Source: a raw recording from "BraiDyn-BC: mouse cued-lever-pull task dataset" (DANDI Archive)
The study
The collection links wide-field calcium imaging of mouse neocortex to behaviour while 25 mice learned, over 15 sessions, to pull a lever for water. The mice were also imaged at rest and, after training, under anaesthesia during sensory stimulation.

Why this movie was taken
It is one of the anaesthetised sensory sessions, an excerpt nobody chose for its content. Female mouse VG1-GC#99 (VGluT1-Cre::Ai162, 150 days old) is head-fixed; excitatory neurons express GCaMP6s. Dorsal cortex is viewed through the intact skull: olfactory bulbs at top, visual cortex at bottom, left hemisphere on the left (rotation or mirroring possible). Signals are population activity, not single cells. Left panel: blue-excited fluorescence, fixed contrast. Right panel: blue minus violet dF/F against each pixel's 25th percentile in the clip, -1.8% (black) to +19.2% (white), brighter = more active; some blood-flow signal may remain on vessels. Stimuli: white noise 3.8-4.8 and 39.2-40.2 s; right whisker pad 14.0-15.0 and 50.1-51.1 s; light flashing to left eye 31.0-32.0 s. Clip 0-59.4 s, 199 frames, about 0.3 s apart, each averaging 9 raw frames, so faster changes are blurred. Motion-corrected by the authors; no bleaching correction. Spatial scale and anaesthetic not stated; no behavioural video.

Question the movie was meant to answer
Does cortical activity change around each stimulus or between stimuli, and if so where, when and for how long?

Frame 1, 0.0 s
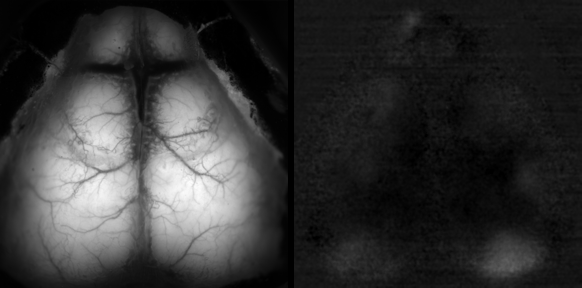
The excitatory neurons of both cortical hemispheres are mostly quiet, except for a patch of raised calcium in posterior cortex on the right. These VGluT1 neurons carry GCaMP6s, which brightens when spiking lets calcium in and then fades over roughly a second or more, so each pixel reports the pooled recent activity of many cells and their processes, weighted toward the upper layers. The fluorescence view shows the olfactory bulbs in front, the two hemispheres either side of the midline sinus, and branching surface vessels that absorb light.

Sensory input normally reaches cortex through the thalamus and largely crosses: right whiskers should drive left barrel cortex, and left-eye light right visual cortex. Sound drives auditory cortex at the far lateral edge, which this view may barely catch. Under anaesthesia early sensory responses often survive, while cortex also generates slow spontaneous waves.

No listed stimulus has begun, yet dF/F is modestly raised over the right, probably visual, cortex, more weakly at the matching left site, and faintly at the front of the left bulb. Central and medial cortex sits near its low baseline. The posterior patch could be spontaneous activity or the tail of a light flash before the clip; one frame cannot separate them.

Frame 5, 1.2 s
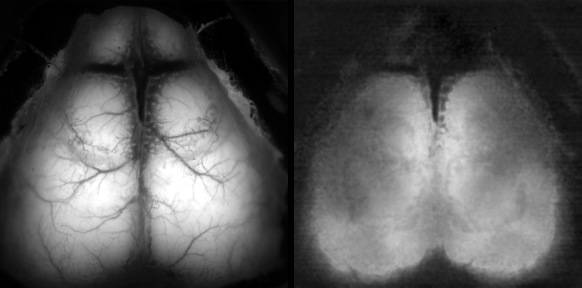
The excitatory neurons of both hemispheres have been swept into a large spontaneous burst, more than two seconds before the first listed stimulus. The right posterior patch was fading at 0.3 s. Calcium then rose faintly at 0.6 s on both sides of the midline in medial parietal cortex and across posterior cortex. By 0.9 s it filled a medial strip reaching frontal cortex, while lateral somatosensory areas stayed low; by 1.2 s these had joined, with the strongest signal along the midline.

This medial-and-posterior to lateral order, nearly matched in both hemispheres, fits a slow wave in which resting neurons switch together into an active "up" state. Recurrent cortical excitation probably carries it, with callosal or thalamic links aligning the two sides. The olfactory bulbs barely change, and the raw fluorescence of the cortex rises too, so whole-field lamp drift or a blood-flow artefact is unlikely. The faded patch's cause remains open, and its role as a trigger is unproven.

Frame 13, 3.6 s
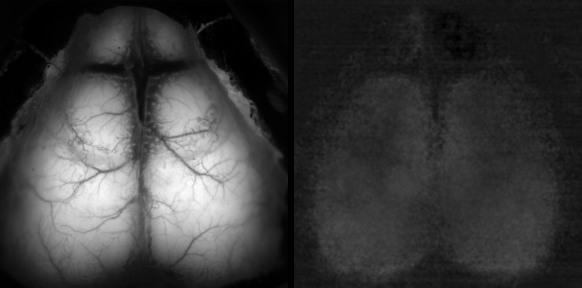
The spontaneous burst has peaked and collapsed, leaving both hemispheres nearly quiet just before the first noise at 3.8 s. The excitatory neurons were most active at 1.5 s, when dF/F reached the top of the scale in medial frontal and cingulate-side motor cortex on both sides, with strong posterior and lateral signal. Anterolateral frontal cortex followed one sample later, still climbing to about 12% at 1.8 s while medial and posterior calcium already fell. Then all areas declined, leaving only a faint, even residue at 3.6 s.

The fall takes about two seconds and is close to exponential with a time constant just over one second, near GCaMP6s's own slow decay, so most neurons probably stopped firing well before the signal faded. In other work, up states end through potassium-current adaptation, synaptic depression and inhibition; none can be told apart here.

The decline is uneven: an oblique somatosensory or parietal patch in the right hemisphere is already lower by 2.1 s and stays so until about 2.7 s, more weakly mirrored on the left. Its neurons were probably recruited less or fell silent sooner; residual blood-flow signal could contribute, although the patch does not follow the large vessel there.

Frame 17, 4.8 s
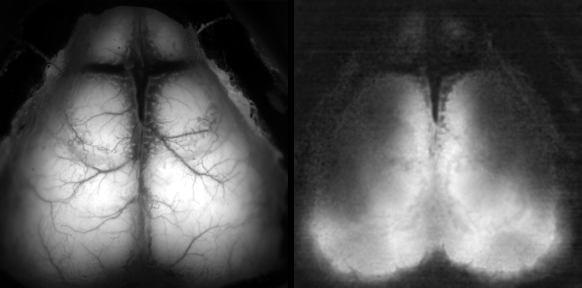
A second bilateral burst recruits the excitatory neurons while the noise plays, but this one spares lateral somatosensory cortex. At 3.9 s, the first sample after noise onset, calcium rises against a falling background at two kinds of site: small spots at both posterolateral margins, and a medial parietal patch, stronger on the left. By 4.2 s these four sites lead a broad medial rise. The steepest rise comes by 4.5 s, and by 4.8 s a midline strip from frontal to retrosplenial cortex and most of posterior cortex are near the top of the scale. An oval within right posterior cortex, probably primary visual, lags behind its surroundings.

Sound may have triggered this: the posterolateral margins lie where auditory cortex should begin, they brighten on both sides as a sound reaching both ears would require, and brief stimuli can set off large waves in slow-wave-state cortex [PMC9722264]. However, the parietal spots had already stopped fading in the sample mostly before the noise, and the unprompted burst about 3 s earlier also opened with paired parietal spots. A spontaneous wave coinciding with an auditory response therefore remains possible. Lateral somatosensory neurons may be less excitable after that burst, or simply not yet reached.

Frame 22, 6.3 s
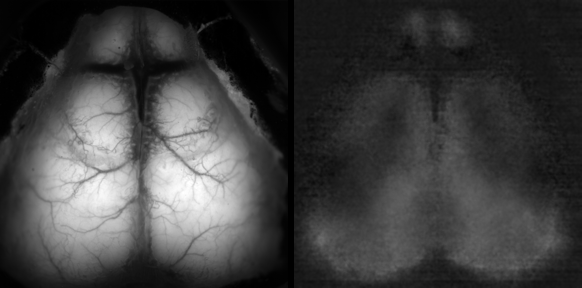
The second burst is ending without ever properly recruiting lateral somatosensory cortex, so its neurons were bypassed rather than merely late. Medial and posterior dF/F falls steadily from its high at 4.8 s to a weak residue by 6.3 s, and lateral somatosensory signal falls with it. Only anterolateral frontal cortex goes the other way, brightening by about 1% on both sides at 5.1 s and again at 6.0 s while the rest of cortex dims. Somatosensory neurons probably stayed less excitable after the burst about 3 s earlier.

The fall begins as the noise stops, but the unprompted burst collapsed at a similar pace, so stimulus offset need not explain it. Retrosplenial cortex dims ahead of the tissue flanking it, and the visual oval blends in as its surroundings fade, suggesting weaker recruitment there. Small posterolateral spots, about equal on the two sides, stay relatively bright. They could include auditory neurons still active after the sound.

Both olfactory bulbs instead brighten by about 5.4 s, and the right stays raised as cortex quiets while the left drifts back. Their VGluT1 output neurons, the mitral and tufted cells, probably follow a separate drive, perhaps breathing, which paces these cells under anaesthesia [PMC7378796], or odour, though residual blood-flow signal is possible.

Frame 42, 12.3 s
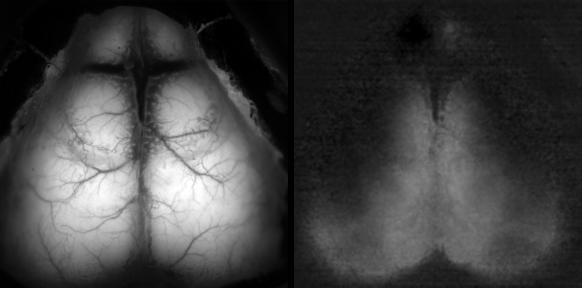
The excitatory neurons have fallen silent for at least three seconds and then started a third bilateral burst, with no stimulus since the noise ended 7.5 s ago. Before the silence, anterolateral cortex, probably lateral motor and somatosensory, brightened as a brief event of its own: at 6.9 s it rose by about 2% on both sides, reaching further into somatosensory cortex on the left, while medial and posterior cortex kept fading. Because it rises against the falling background, it looks less like the burst's late edge than like the same band that flickered at 5.1 and 6.0 s.

From 8.4 to 11.4 s nearly all cortex sits near baseline, a likely down state. Frontal areas on both sides reach their floor around 9 s and again by 11.4 s, with a weak flicker between, from reduced firing or residual blood-flow signal. Calcium returns along the midline and in posterior cortex at 12.0 s and has surged by 12.3 s, while lateral somatosensory cortex stays dark and a right visual oval again lags.

Repeating this pattern without sound makes a spontaneous origin for the second burst's wider spread more plausible, without excluding a sound trigger. The left bulb is now low and the right slightly raised, so the bulbs are not simply following cortex.

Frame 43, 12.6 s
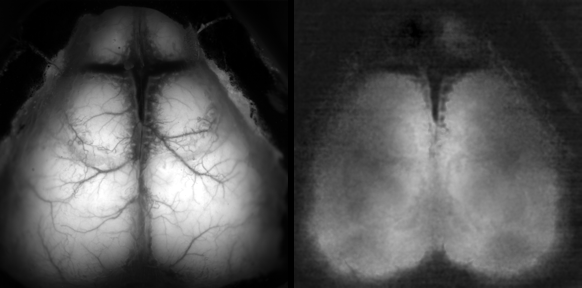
The third burst has now recruited lateral cortex as well, making it more like the first burst than the second. In about 0.3 s, excitatory neurons in lateral frontal and somatosensory areas of both hemispheres go from near baseline to moderate calcium, while medial frontal and parietal cortex climbs further and stays the most active. The medial-and-posterior to lateral order therefore repeats, still with no stimulus; the whisker stimulus is 1.4 s away.

The second burst began only about 3 s after the first and largely spared lateral cortex, whereas this one follows a quiet spell of several seconds. That fits the idea that lateral neurons needed time to recover from adaptation or synaptic depression, as in other work where stimuli arriving within about 2 s of a slow wave often fail to start another [PMC9722264]. Three bursts cannot prove it, and the brief anterolateral event at 6.9 s shows that part of lateral frontal cortex could fire soon after a burst.

Recruitment remains uneven. Oblique somatosensory or parietal patches on both sides, the right visual oval and the retrosplenial midline stay dimmer than their surroundings, so these areas probably join later or more weakly.

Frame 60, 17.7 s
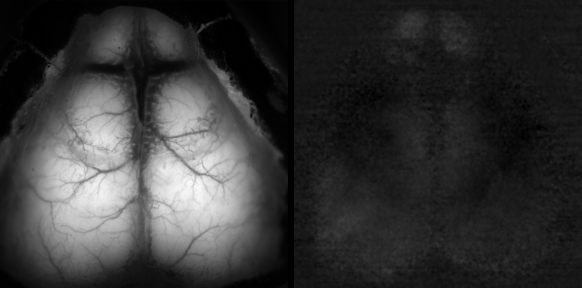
The excitatory neurons fire a fourth bilateral burst during right-whisker stimulation, and this one opens on the left. The third burst peaks by 12.9 s and has fallen by a little over half at 13.8 s. At 14.1 s, the first sample after whisker onset, a left posterolateral somatosensory patch, probably barrel cortex, rises by about 1.4% while its right partner still falls; anterolateral frontal cortex also brightens slightly on both sides. By 14.4 s medial and posterior cortex of both hemispheres joins, and by 15.0 s medial frontal cortex is near the top of the scale while lateral frontal and anterior somatosensory areas stay low.

The left lead fits crossed whisker input reaching barrel cortex just before, and perhaps tipping, a cortex-wide up state; in other work somatosensory stimuli start such waves in the stimulated area [PMC9722264]. The same site was weaker on the left than on the right after the noise, so a fixed left bias does not explain it, and it still holds a faint left residue at 17.7 s. It is one trial, and a spontaneous burst could have been due.

As the burst fades, anterolateral frontal cortex brightens again on both sides at 16.2-16.5 s. Both bulbs rise from 14.1 to about 15.5 s, during the burst and the start of its decline.

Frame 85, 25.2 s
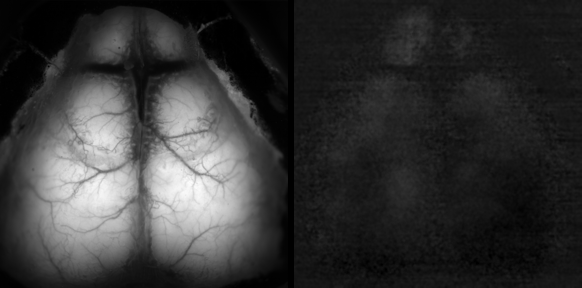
The excitatory neurons fire a fifth bilateral burst with no stimulus, about four seconds after the whisker-period burst, and then leave most of cortex quiet. It appears in medial frontal cortex at 18.6 s, fills the midline and posterior cortex by 18.9 s and peaks at about 19.2 s, while lateral frontal and somatosensory areas stay low. The lateral-sparing form therefore needs no sensory input, which means the form alone cannot show that noise or whisker stimulation produced it, and fits incomplete lateral recovery.

Anterolateral frontal cortex then fires by itself. It brightens on both sides at 21.3 s, 23.1 s and 24.6 s, by up to 3-4% within one or two samples, while medial and posterior cortex sinks to baseline. These brief paired events suggest a bilateral frontal-motor circuit that can activate during a down state of the rest of cortex. Tiny shifts of a detail beside the head accompany them, so small movements may contribute.

By 25.2 s the last frontal event is fading, and a new, faint rise appears in left medial parietal cortex, the tissue that led the second burst. The left bulb stays bright through this burst, so any link between bulb brightening and cortical quieting looks weak.

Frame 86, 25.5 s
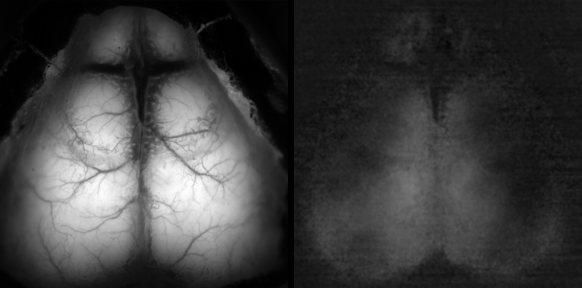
The excitatory neurons are starting a sixth bilateral burst, with no stimulus near: the whisker stimulus ended over ten seconds ago and the light is still 5.5 s away. Within about 0.3 s, calcium rises from near baseline to a moderate level along the midline from medial frontal to retrosplenial cortex and across much of posterior cortex. Lateral frontal and somatosensory areas stay low, as at earlier onsets.

The left medial parietal patch that was faint at 25.2 s is now the brightest site, with a weaker right counterpart. It is better read as the burst's leading edge than as an isolated local change. The second burst also appeared first there, so this tissue may be a recurrent starting point, although a deeper or thalamic source is possible. The faint lateral frontal signal has instead receded.

A left visual patch and right posterolateral cortex lag. After several quiet seconds, the recovery idea predicts that lateral cortex should join next.

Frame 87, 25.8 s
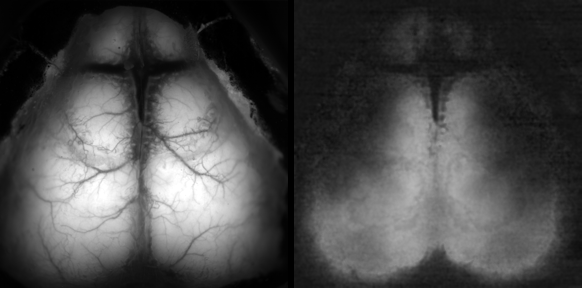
The sixth burst is still building, and its excitatory neurons have so far stayed within medial and posterior cortex. In 0.3 s, dF/F rises steeply from medial frontal to retrosplenial cortex and across posterior cortex in both hemispheres. Lateral frontal and somatosensory areas remain near baseline, so the predicted lateral recruitment has not happened yet. The third burst looked similar at 12.3 s, one sample before lateral cortex joined, so this does not yet count against the recovery idea.

The left hemisphere still leads. Medial parietal cortex stands near 12% on the left against 9% on the right, a gap as large as at 25.5 s, although both sides are now climbing at the same rate and posterior cortex near the midline is almost matched. Local recurrent excitation on the left, followed by callosal or shared thalamic drive to the right, would produce this small lag. GCaMP6s rises over a few hundred milliseconds, so part of this climb may reflect spikes already fired.

Visual patches on both sides and the retrosplenial midline stay dimmer than their surroundings, again suggesting later or weaker recruitment there. The bulbs brighten only slightly.

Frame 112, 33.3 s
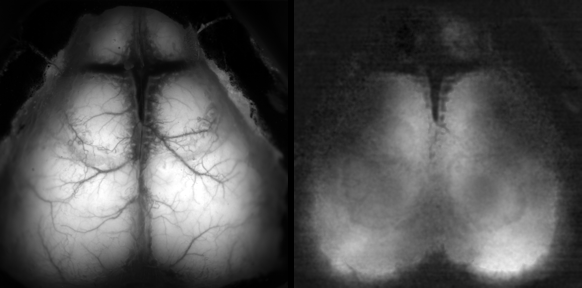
The left-eye flash (31.0-32.0 s) evokes a response in right visual cortex that comes first and is followed by a seventh bilateral burst. At 31.2 s, the first sample after onset, excitatory neurons in right primary visual cortex rise by about 3% while the rest of cortex is quiet. By 31.5 s they reach about 8%, the left visual site and the midline have begun to follow, and medial frontal cortex climbs only from 31.8 s. The burst peaks at 32.7 s, with right visual cortex near 19% and still brightest at 33.3 s.

The side and timing fit crossed retinal input through the thalamus, and the posterior-to-anterior spread, completed within about a second, suggests that visual cortex tipped the rest into an up state; in other work flashes to one eye start slow waves in visual cortex that travel forward [PMC9722264]. The signal outlasts the flash, so it is not stray light. This patch usually lagged in earlier bursts, and it matches the one at 0.0 s, making an earlier flash plausible there.

The sixth burst had faded by 28.2 s with almost no lateral signal, weakening the simple recovery idea. Anterolateral frontal cortex fired alone at 29.4 and 30.6 s. Parietal tissue that glowed at 28.8 s is a dark oval on the right at 32.1 s, and somatosensory cortex fills in by 32.7 s.

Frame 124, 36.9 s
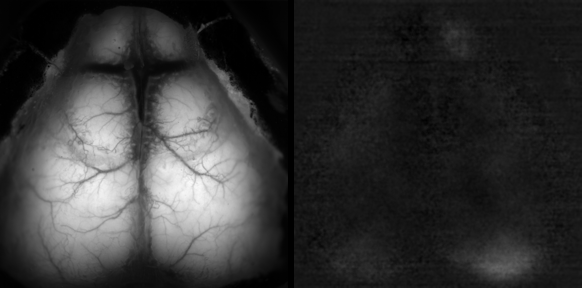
The excitatory neurons have ended the seventh burst almost everywhere, but right visual cortex stays active nearly five seconds after the left-eye flash stopped. By 33.9 s the medial burst is already waning and both visual patches stand out, the right more strongly, after a shoulder at 33.6-33.9 s in which they fade more slowly than other cortex. By 34.8 s most other cortex is near baseline. The left patch then fades to almost nothing by 36.9 s. The right instead brightens slightly at 36.0 s, as the left goes on falling, spreads toward the midline and still holds about 4% at 36.9 s.

GCaMP6s decay alone would have faded smoothly, so the shoulder and the right-only second rise suggest continued or renewed firing, perhaps from recurrent or thalamocortical after-activity. The crossed side agrees with the light response, though one flash cannot exclude a later local spontaneous event. The left patch could reflect callosal spread, stray light reaching the right eye, or the burst itself.

At 35.4 s an anterolateral frontal band brightens on both sides by more than 3%, with a smaller repeat at 36.3 s, while the rest of cortex fades. It resembles the events before the flash and probably runs independently of it. The right bulb stays raised independently of cortex.

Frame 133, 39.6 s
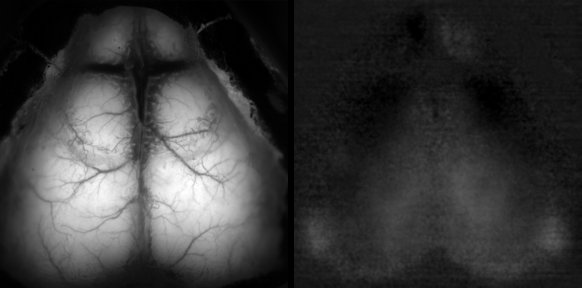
The second noise has probably set off the eighth bilateral burst, with auditory cortex first. At 39.0 s the excitatory neurons are almost uniformly quiet. At 39.3 s, the first sample after sound onset, compact spots at both posterolateral margins, likely auditory, rise by about 1%, with a weaker rise in right medial parietal cortex and nothing elsewhere. By 39.6 s the spots reach 4-5%, rivalled only by a broader medial parietal and posterior rise. Bilateral spots suit a sound reaching both ears, and their repeat in the first sample of both noises strengthens the auditory reading. The wider rise could be an up state tipped by thalamic or auditory input; the right parietal start, also seen without stimuli, leaves a coinciding spontaneous wave possible. A burst has now accompanied all four stimuli, though frequent spontaneous ones still allow coincidence.

Before this, right visual activity faded to under 1% by 39.0 s, about seven seconds after the flash ended. A brief anterolateral frontal event appeared on both sides at 37.5-37.8 s and was nearly gone by 38.4 s. That tissue is now darkest, consistent with local refractoriness, although residual blood-flow signal could contribute.

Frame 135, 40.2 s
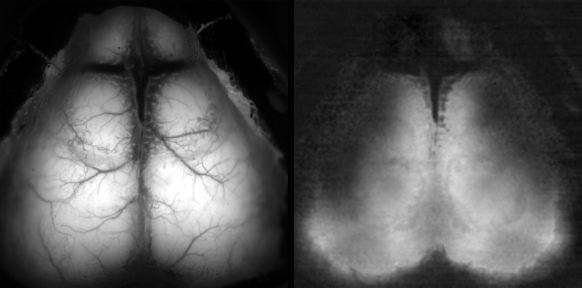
The eighth burst has grown to nearly full strength while the noise plays, its excitatory neurons filling medial and posterior cortex on both sides. In the 0.3 s to 39.9 s, calcium climbs steeply from medial frontal to retrosplenial cortex and around the posterior rim; by 40.2 s the tissue flanking the midline rivals the probable auditory margins. Because frontal and parietal cortex rise almost together, a simple crawl outward from the auditory spots is unlikely. Shared thalamic drive or fast long-range cortical links fit better, though 0.3 s sampling could hide a rapid spread.

The margins brightened in the first sample after onset in both noises, before most of the burst, supporting an auditory response that precedes and then merges with it.

Lateral frontal and somatosensory neurons remain mostly silent. Medial cortex had rested for several seconds, but anterolateral tissue had been active at 37.8 s, so local recovery may matter more than time since the last whole burst. Visual ovals on both sides lag again, as before the flash, so light-induced fatigue need not explain this.

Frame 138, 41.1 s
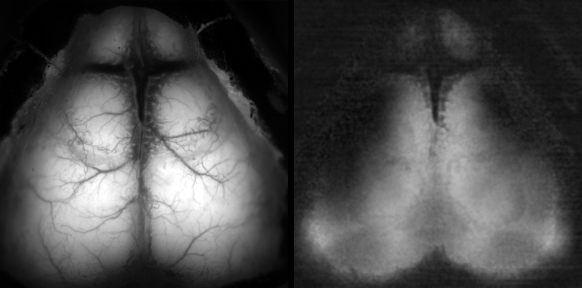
The eighth burst has peaked and begun to decline without recruiting lateral frontal cortex. Its excitatory neurons reach their highest calcium around 40.5 s, hold near that level at 40.8 s, and are clearly dimmer across medial and posterior cortex by 41.1 s. Because GCaMP6s decays slowly, population firing probably began falling before this. The drop follows noise offset at 40.2 s, but unprompted bursts also end this quickly.

The probable auditory margins, nearly equal on the two sides, peak with the burst and fade in step with medial cortex, by about a fifth from 40.8 to 41.1 s. They stand out again mainly because the neighbouring visual ovals fade sooner. Retrosplenial cortex, which peaked by 40.2 s, also dims ahead of its flanks. This supports weaker or shorter recruitment in visual and retrosplenial cortex rather than a mere delay, and gives no clear sign of extra auditory firing after the sound.

On the right, activity spreads modestly into lateral parietal cortex, while lateral frontal tissue on both sides darkens further. Those neurons may be refractory or receiving less drive, although residual blood-flow signal could contribute. Both bulbs start brightening while cortex is still near peak, so cortical quieting is unlikely to be the cause.

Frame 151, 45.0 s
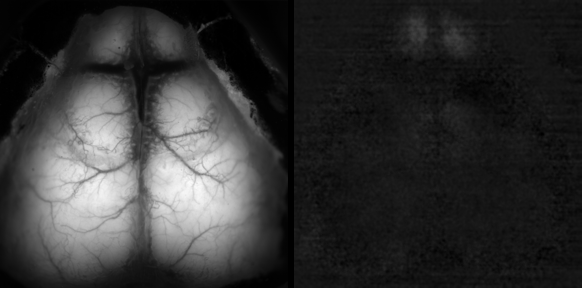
As the eighth burst ends, anterolateral frontal cortex fires twice on its own schedule. At 41.7 s the excitatory neurons of lateral frontal cortex, dark at 41.1 s, jump by about 3% on both sides, with left somatosensory cortex, while medial and posterior calcium keeps falling. Because this band rises against the fading burst, it is probably a separate frontal event overlapping the burst's tail rather than a slow sweep outward.

Nearly all cortex is close to baseline by 43.2 s. From 43.5 to 43.8 s both anterolateral frontal areas brighten again, reaching toward somatosensory cortex, while medial parietal and posterior cortex stays quiet. At 44.1 s the signal shifts inward to medial frontal cortex, and it fades by 45.0 s. With no stimulus since 40.2 s and similar events through the previous twenty seconds, this looks like a recurring spontaneous pattern, probably a frontal-motor network with its own excitability cycle. A detail beside the head shifts during the second event, so a small movement may accompany or contribute to it, but no such shift accompanies the first.

By 45.0 s cortex is silent, with right frontal tissue lowest. The left bulb has risen to match the right, and both outlast the cortical events.

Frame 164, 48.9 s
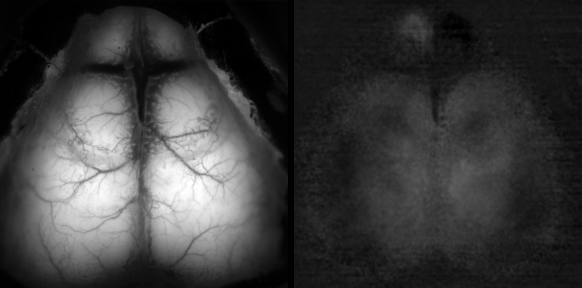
The anterolateral network fires again on its own before a ninth bilateral burst begins, about 1.5 s ahead of the second whisker stimulus. Excitatory neurons in lateral frontal cortex brighten on both sides at 45.6 s and more strongly at 46.5-47.1 s, with more somatosensory signal on the right, and fade by 48.3 s, while medial and posterior cortex stays at or below its earlier low level. This repeat, without a stimulus, supports a frontal-somatosensory circuit that can activate separately. Fine midline ripples and a shifted detail beside the head at 46.5-47.1 s show slight movement accompanying it.

The ninth burst starts differently from the earlier ones. At 48.6 s calcium rises in a frontal ring on both sides together with right parietal cortex; by 48.9 s the rise covers frontal, parietal and posterior cortex, with medial parietal cortex highest on both sides. Anterolateral frontal tissue therefore helps lead despite its recent activity, weakening my local-refractoriness explanation, although dim motor or forelimb ovals remain near those bands. Because this burst precedes whisker stimulation, its later growth cannot simply be credited to touch.

The right bulb falls below baseline while the left stays raised, so their drives differ.

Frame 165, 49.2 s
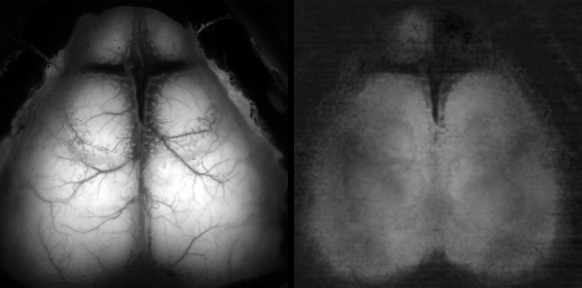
The ninth burst now engages nearly all dorsal cortex, still 0.9 s before the whisker stimulus, so this rise is spontaneous with respect to the listed stimuli. Within about 0.3 s, excitatory neurons in frontal, parietal and posterior cortex of both hemispheres climb from weak to moderate calcium. The right parietal lead largely evens out, and posterior margins that were dark a moment ago catch up, which fits shared thalamic drive or fast long-range cortical links better than slow local spread.

Lateral frontal cortex rises with the medial strip instead of staying dark, as it did early in most bursts. The dim motor or forelimb ovals also largely fill in, so those neurons were delayed rather than blocked. This further weakens recent local activity as a simple predictor of recruitment.

Left lateral somatosensory cortex, oblique parietal patches, retrosplenial cortex and parts of visual cortex still lag. Any whisker response must now be distinguished from this burst, ideally as a left-sided excess in barrel cortex. The bulbs keep their asymmetry despite the cortical surge.

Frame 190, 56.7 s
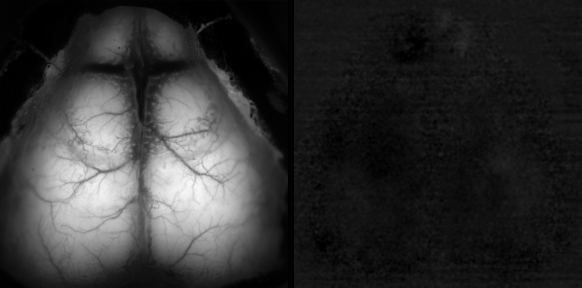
The ninth burst peaks before the second whisker stimulus, and the stimulus then adds a second, left-sided rise. Excitatory neurons in nearly all cortex reach a first peak at 49.8 s, when lateral somatosensory signal is higher on the right, and dip at 50.1 s. At 50.4 s, just after whisker onset, left lateral somatosensory cortex, probably barrel cortex, jumps by about 4%, and left medial frontal cortex also brightens, while right barrel cortex is flat or falling. By 50.7 s the left site stands near 14% against 10% on the right, reversing the earlier bias, and posterior cortex rises again on both sides.

This is the expected pattern for crossed touch input reaching barrel cortex and, through known barrel-to-motor connections, frontal whisker areas. The burst itself began earlier, so touch did not start it but appears to have prolonged it. The left excess persists at 51.6 s and leaves a faint residue at 54.3 s. The dip before it and the flat right side make a simple continuation of the burst unlikely, though this is one trial.

Oblique parietal patches, visual ovals and retrosplenial cortex remain weaker. Anterolateral frontal cortex brightens on both sides at 51.6 s, 53.1 s and, in an otherwise quiet cortex, 55.5 s; by 56.7 s it is silent. The bulbs' asymmetry has reversed, left now lower.

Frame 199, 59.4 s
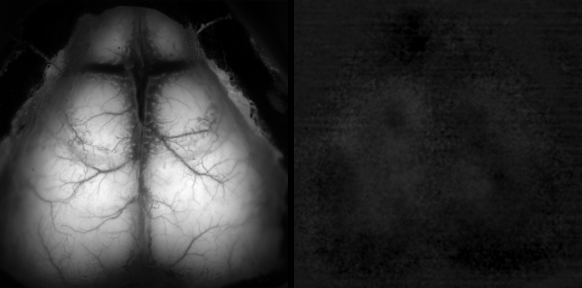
The anterolateral frontal network fires once more, cortex falls into its deepest quiet, and a new widespread rise begins as the clip ends. At 57.0 s excitatory neurons in both anterolateral areas brighten alone, about 1.5 s after their last event, and are nearly back to baseline by 57.6 s. Such quick refiring argues against a long local refractory period.

Frontal cortex on both sides then sinks to its lowest by 58.8 s while the midline sinus does not, so lamp drift is unlikely. Reduced firing is probable, though residual blood-flow signal after the frontal events could deepen the dip. A similar dip preceded the third burst.

By 59.4 s calcium rises faintly across frontal and parietal cortex, more on the left, sparing a left frontal oval and the posterior margin. This resembles the ninth burst's onset, but whether it becomes a tenth is unseen. With no stimulus for over eight seconds, it is probably spontaneous, and a reminder that bursts overlapping stimuli may be coincidental.

